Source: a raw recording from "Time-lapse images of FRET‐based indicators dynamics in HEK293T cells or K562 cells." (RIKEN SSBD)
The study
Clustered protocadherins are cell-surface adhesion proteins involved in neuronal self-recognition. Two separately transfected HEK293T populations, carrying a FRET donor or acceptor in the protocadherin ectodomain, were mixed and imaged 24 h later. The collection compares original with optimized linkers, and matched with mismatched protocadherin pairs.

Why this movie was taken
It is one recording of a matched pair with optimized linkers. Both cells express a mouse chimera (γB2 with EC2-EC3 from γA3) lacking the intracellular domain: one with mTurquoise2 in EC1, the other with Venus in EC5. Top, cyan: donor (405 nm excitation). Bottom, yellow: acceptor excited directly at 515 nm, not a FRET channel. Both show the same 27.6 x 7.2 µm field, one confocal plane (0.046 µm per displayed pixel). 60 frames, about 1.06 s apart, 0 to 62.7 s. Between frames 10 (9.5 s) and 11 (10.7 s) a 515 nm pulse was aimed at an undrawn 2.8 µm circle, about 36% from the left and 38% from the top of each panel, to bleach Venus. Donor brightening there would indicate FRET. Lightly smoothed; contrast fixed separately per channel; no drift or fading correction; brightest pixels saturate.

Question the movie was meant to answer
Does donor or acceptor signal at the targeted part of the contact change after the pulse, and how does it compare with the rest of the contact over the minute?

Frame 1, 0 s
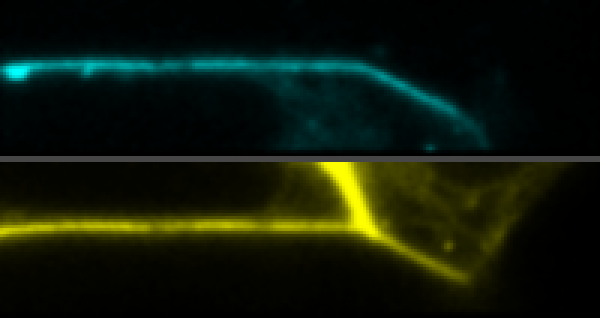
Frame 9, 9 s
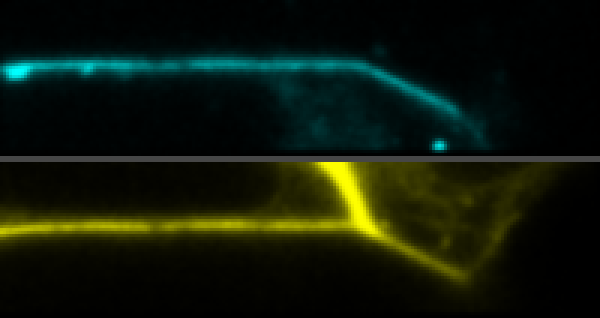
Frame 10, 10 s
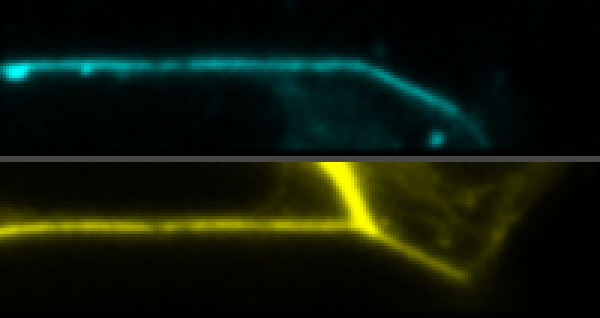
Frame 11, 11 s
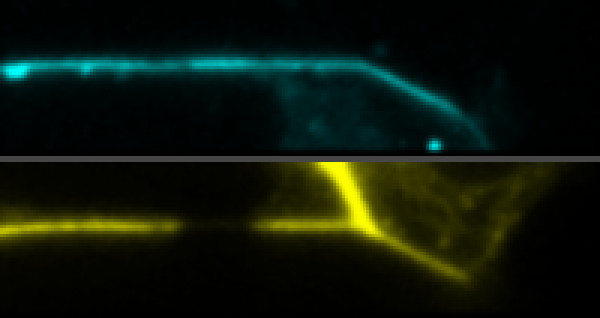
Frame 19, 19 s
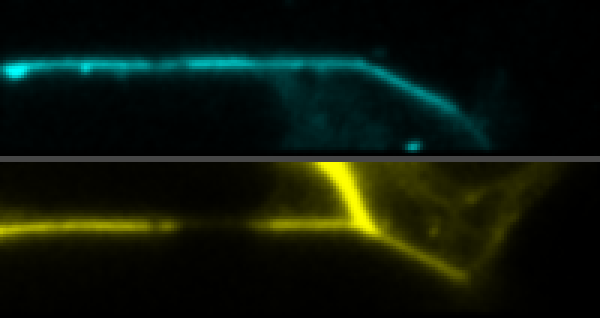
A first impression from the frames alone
The contact may slide and compact lengthwise without letting Venus into the bleached patch. Frames: the three-cell junction creeps about 0.4 µm toward the target. The bleached patch shifts only about 0.2 µm and keeps its width, and the far left and the right tip barely move. Established knowledge: trans and cis ectodomain bonds can build extended protocadherin arrays. Inference: the stretch between patch and junction shortens, so the layer may behave as a deformable sheet carried by the membranes while its molecules hardly exchange. The chimeras lack the intracellular domain, so any force on the layer would have to arrive by another route. Out-of-plane tilt or membrane folding could also produce apparent shortening.

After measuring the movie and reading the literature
Contact shifts sideways; claimed squeezing not found
In this one movie the protocadherin contact drifts about 0.2 µm in a minute, and the distance from the bleached patch to the three-cell corner stays the same by most measures, so the apparent squeezing is better explained by a bright neighbouring yellow wall that shifts or tilts.

Tests the claim needs but that cannot be run come first: there is one plane, no membrane dye, one bleached patch and no inhibitor, so force and true three-dimensional strain are untested. The test that could be run, patch-to-corner distance against an injected squeeze, came out against the claim.

The proposed biology is that a layer of bonded protocadherins is squeezed lengthwise between a bleached mark and the point where three cells meet, while its molecules stay put. The evidence is one corner in one movie.

The bleached patch did shift left about 0.2 µm and kept its half-height width, and the ends moved less. The corner moved by a similar amount when judged on the donor side. Four of five corner measures show no clear change in distance to the patch; the donor bend gives +0.009 µm, interval -0.036 to 0.052, on 4.49 µm. The Venus left flank disagrees, at -0.163 µm. Warping the real images by an amount expected to read -0.082 µm was recovered as -0.071 to -0.084, so a net squeeze of that size would have shown.

The 0.4 µm comes from the Venus channel: a box at the corner moves 0.41 µm there and 0.18 µm in donor. That channel is dominated by a saturated wall between two Venus cells. Fading reproduces the retreat of its right flank, but not the position of its left flank. The wall therefore truly shifts, widens or tilts; one plane cannot say which.

The layer is not shown to be rigid. One donor dip approached the patch by 0.12 µm and left the corner by 0.15 µm, a Venus dip moved 0.50 µm, and some gaps left of the patch shortened by 0.10-0.27 µm. Venus in the stretch ended 5% above the left contact. These are mostly one to two raw pixels, with evolving texture. The 0.8-pixel smoothing, averaging of frames, saturation and single plane could all produce or hide such changes.

Cruder distances in the other movies shortened in three of five, including one mismatched pair, and not in two. They use contact ends and spots that can themselves move, so they neither repeat nor exclude compaction.

Little refilling of the patch is seen in all six movies, mismatched pair included. It cannot be assigned to matched bonds across cells. Ordered arrays of tail-less γB4 (PMC11830823) and fast recovery of tail-less E-cadherin (PMC4728362) give context only. In the parts read, the source paper uses the bleach only for FRET efficiency. The nearest assay in print is PMC3817131.

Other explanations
1. Net compaction from patch to corner. For: Venus left flank gap -0.16 µm; Venus 5% relatively higher; edge to dip 101 -0.12 µm. Against: kink, donor dip and Venus right flank show none, and injected compaction of this size was recovered. About 7%.
2. The Venus wall slides or tilts relative to the donor layer. For: wall left flank -0.48 to -0.72 µm against right flank about -0.2; fading cannot explain the left flank. Against: saturated and one plane, so slide, widening and tilt cannot be separated. About 60%, compatible with the best explanation.
3. Local non-uniform strain or moving membrane folds that cancel. For: opposite changes at dip 101; Venus dip 103 -0.50 µm; shortening left of the patch. Against: about one raw pixel, texture evolves, no membrane dye. About 35%, compatible.
4. Stage drift alone. For: left blob, donor tip and centre all shift left. Against: Venus tip -0.02 and right-cell interior -0.01 µm in x. About 5%.
5. Out-of-plane tilt or focus change. Not testable in one plane; about 20% as contributor.

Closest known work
Nearest in assay: PMC3817131 (opened, selected passages): bleached marks and kymographs on elongating Drosophila contacts show adherens-junction segments spreading or condensing. Different molecule and tissue. Nothing new is left over from the compaction claim here.
PMC8593154 (opened): source; same constructs and bleach; no motion or mobility analysis in what was read.
PMC11830823 (opened, selected passages): tail-less protocadherin γB4 forms an ordered zigzag array at HEK293 contacts; static tomography, other isoform. A possible, untested reason for poor exchange.
PMC4728362 (opened, selected passages): tail-less E-cadherin recovers quickly with a lower immobile fraction; contrasts with little refilling here.
PMC6037471 (opened, selected passages): vertices slide along cell peripheries in Drosophila; relevant to the wall rival.
PMC3847041 (opened, only the abstract returned): N-cadherin cis/trans mutants; not a test.

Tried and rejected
- First ridge trace jumped onto a cytoplasmic donor vesicle; replaced by a constrained ridge.
- Texture cross-correlation discarded at patch edges and tip, where correlation fell or hit the search limit.
- Venus dip 26 tracking jumped to another dip; not used.
- Fixed-brightness flanks rejected as position markers: fading alone moves the right flank. But fading fails for the left flank, so my first explanation by fading was narrowed.
- First positive control used one noise realisation and tested only the Venus peak; replaced by repeated 2D injection covering peak, kink and dip.
- A straight-line strain fit (0.0008 +/- 0.0044 per µm) is not used as proof of rigidity, because it averages over the opposite local changes.
- Landmark tracking failed in two other movies in a check and was redone with a band projection; the donor-end landmark in 190417_04 stayed noisy (frame SD 0.175 µm).
- Script failures at the end of a check and in a check were rerun in checks.
- Searches found no direct mobility measurement for protocadherins; not exhaustive.

